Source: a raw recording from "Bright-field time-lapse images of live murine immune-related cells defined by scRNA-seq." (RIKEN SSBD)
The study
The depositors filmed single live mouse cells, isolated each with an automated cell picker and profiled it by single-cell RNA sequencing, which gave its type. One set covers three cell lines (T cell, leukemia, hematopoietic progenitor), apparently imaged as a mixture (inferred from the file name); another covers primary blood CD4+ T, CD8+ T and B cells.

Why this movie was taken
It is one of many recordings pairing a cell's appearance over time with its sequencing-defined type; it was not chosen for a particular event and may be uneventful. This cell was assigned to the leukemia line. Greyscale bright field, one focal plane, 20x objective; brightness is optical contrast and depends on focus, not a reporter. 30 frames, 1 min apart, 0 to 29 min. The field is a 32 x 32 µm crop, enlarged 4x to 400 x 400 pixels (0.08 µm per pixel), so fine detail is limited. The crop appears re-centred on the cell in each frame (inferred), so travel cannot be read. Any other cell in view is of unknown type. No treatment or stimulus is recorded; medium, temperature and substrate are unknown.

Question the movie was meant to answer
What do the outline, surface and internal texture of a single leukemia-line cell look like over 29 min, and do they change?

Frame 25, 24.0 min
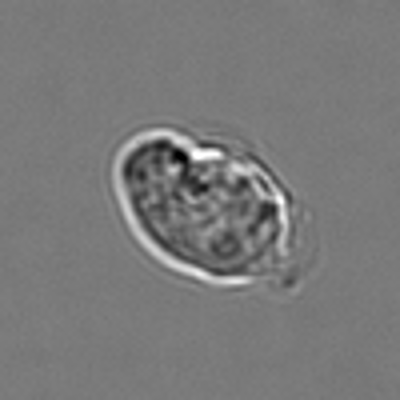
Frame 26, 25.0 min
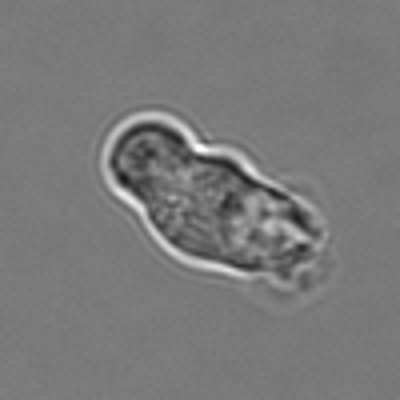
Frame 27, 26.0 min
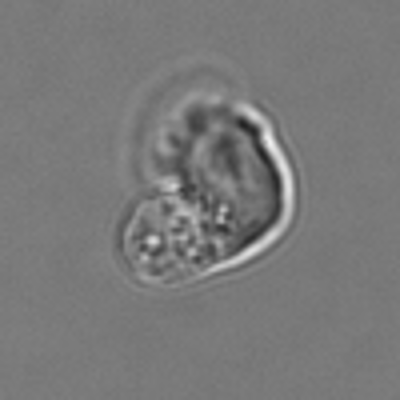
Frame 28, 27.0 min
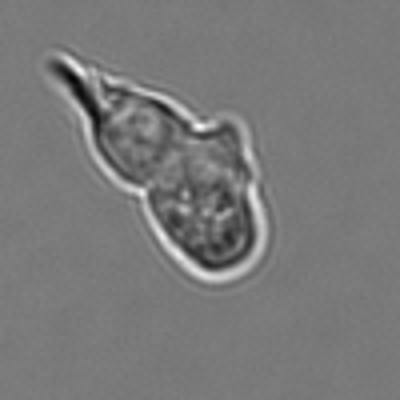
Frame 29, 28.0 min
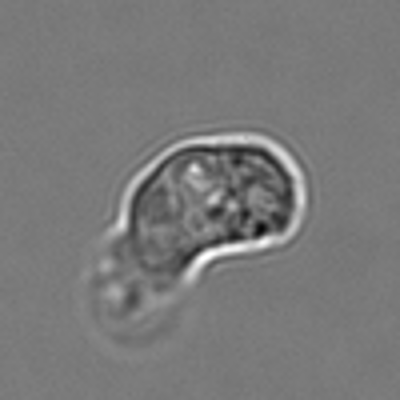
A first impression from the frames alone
Possible front-rear reversal through a folded intermediate within two minutes. At 25 min the cell is long, with a smooth lobe at one pole and a crumpled, veiled pole opposite. At 27 min it is long again on nearly the same line, but the ends are exchanged: the formerly veiled side is a smooth, granule-filled lobe and a thin flap projects from the other side. The comma at 26 min already carries its knobs and faint veil toward the new flap side. The cell may have dismantled one active end and built another at the opposite pole instead of turning gradually. This is the clearest break in an otherwise persistent direction. A fast U-turn or roll would give the same two endpoints.

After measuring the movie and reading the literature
Apparent head–tail swap is a tight U-turn
One crawling mouse leukemia cell that seems to swap its front and back within two minutes in a re-centred movie most likely makes a tight U-turn, as shown by recovering its real path from the faint background pattern; whether the same front is kept through the first minute of the turn was not seen.

What could not be tested comes first. No marker follows the front, granules or nucleus, and nothing is seen between 25 and 26 min. This is one event in one cell.

The cell is long at 25 min, with a smooth lobe upper left and a veil lower right; a comma at 26 min; and long again at 27 min on nearly the same line, with a flap upper left and a granular lobe lower right. Those appearances are real. The reader proposed that the cell rebuilt its front at its former rear, and allowed that a U-turn would give the same endpoints.

Re-centring of the crop hides travel, and that excerpting produced the apparent swap. A faint fixed background gives the travel back. Sixty-four of 110 frame pairs registered and agree with one another; scores exceed mismatched and flipped controls except for the last link, which longer gaps confirm. A drifting speck agreed in 3 of 5 steps and missed by about 1.5 um in two.

The track shows a persistent down-right run, then a loop: headings -56, 26, 111, 156 and -121 degrees, four of four turns counter-clockwise, 296 degrees in all, never below 6.4 um/min. With 1.5 um error on every step the sense of turning survives in 99% of simulations, with 3 um in 86%. The outlines at 25 and 27 min overlap by 1%. The later lobe is therefore not the old veil converted in place.

The veil is probably the front. Read by eye, not blind, it points within 90 degrees of the next step in 25 of 28 frames; an automatic rim axis agrees in 22 of 26 here and 13 of 13 in another leukemia cell. Against this, before the loop the eye reading (21 of 24) does not beat shuffling (p = 0.12), because the heading hardly varies; a dark-blob axis fails in this cell (15 of 26); and in a third leukemia cell the tests are mixed.

A new front raised on the flank in the unsampled minute stays possible: the hand-read axis turns 113 degrees and the tip moves about 17 um. Cause and mechanism are untested.

None of five other movies shows an exchange of ends; two polarised leukemia cells keep their axis in 58 of 58 steps. The record has no paper. U-turns in place of repolarisation are described for neutrophils and HL-60 cells (PMC8595366; PMC10553818). This is an ordinary turn seen through a moving crop; the by-product is that travel can sometimes be recovered from these crops.

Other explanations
1) In-place front-rear reversal (the reader's favoured reading), about 3%. FOR: exchanged ends in the crop at 25 and 27 min. AGAINST: outlines 2 min apart overlap by 0.01; travel rotates through right and up in 4 of 4 same-sense turns; speed does not fall below 6.4 um/min at 1-min sampling.

2) The old front collapses between 25 and 26 min and a new one forms on the flank, then the cell turns, about 14%. FOR: hand-read axis changes 113 deg and the front tip shifts about 17 um in one unsampled minute, about twice the body's speed. AGAINST: continuous curved body, maintained speed. Not separable at this frame rate.

3) Passive roll or drift by flow or stage motion, about 2-3%. FOR: steps unrelated to the veil in plate13_12; out-of-focus veils. AGAINST: little-moving cells bound jitter at 3-4 um per step; polarity axis agrees with travel in 22 of 26 steps.

4) Registration error creating the loop, under 1%. FOR: two speck steps missing by 1.5 um, weak last link. AGAINST: multi-gap closure, null scores, error simulation.

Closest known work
PMC8595366 (opened, search passages; neutrophil-like HL60 cells in channels) is nearest. Same: its introduction states, citing earlier work, that polarized neutrophils often steer their original front to make a U-turn instead of repolarizing. Differs: human line, and the study forces reversals by receptor stimulation in 1D channels where a U-turn is impossible.

PMC10553818 (opened, search passages; HL-60 with light-controlled PI3K). Same: stimulation at the back made cells u-turn or depolarize, and directional stimuli generally gave continuous turning as opposed to depolarization-repolarization. Differs: stimulated, human, fluorescent reporters.

PMC2808253 (search result only, not opened): migrating leukocytes have a lamellipodium front and uropod rear.

PMC3096608 (opened, no matching passage).

Left as new: only that one unstimulated (as recorded) mouse leukemia-line cell does this; not a new behaviour.

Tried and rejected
A halo-brightness polarity measure was too erratic. The dark-blob axis tracks the knob in plate11_14 and plate13_12 but not in the main cell, which has no dark knob: it jumps over 120 deg at 9 of 29 main steps, so it cannot test this event. A first registration pass failed for 29->30; a revised mask and multi-gap least squares solved it. Plate11_14 and plate15_58 tracks are disconnected (ranks 27 and 23 of 30); their overall speeds are not used, and the plate11_14 axis test (13 steps) excludes implausible jumps by a speed limit only. The 27-min outline lies about 4 um off the crop centre, possibly because the depositors' centring caught one lobe. An earlier setback at 7-9 min (rounding, one backward step) also breaks persistence, so the late event is not the only break.

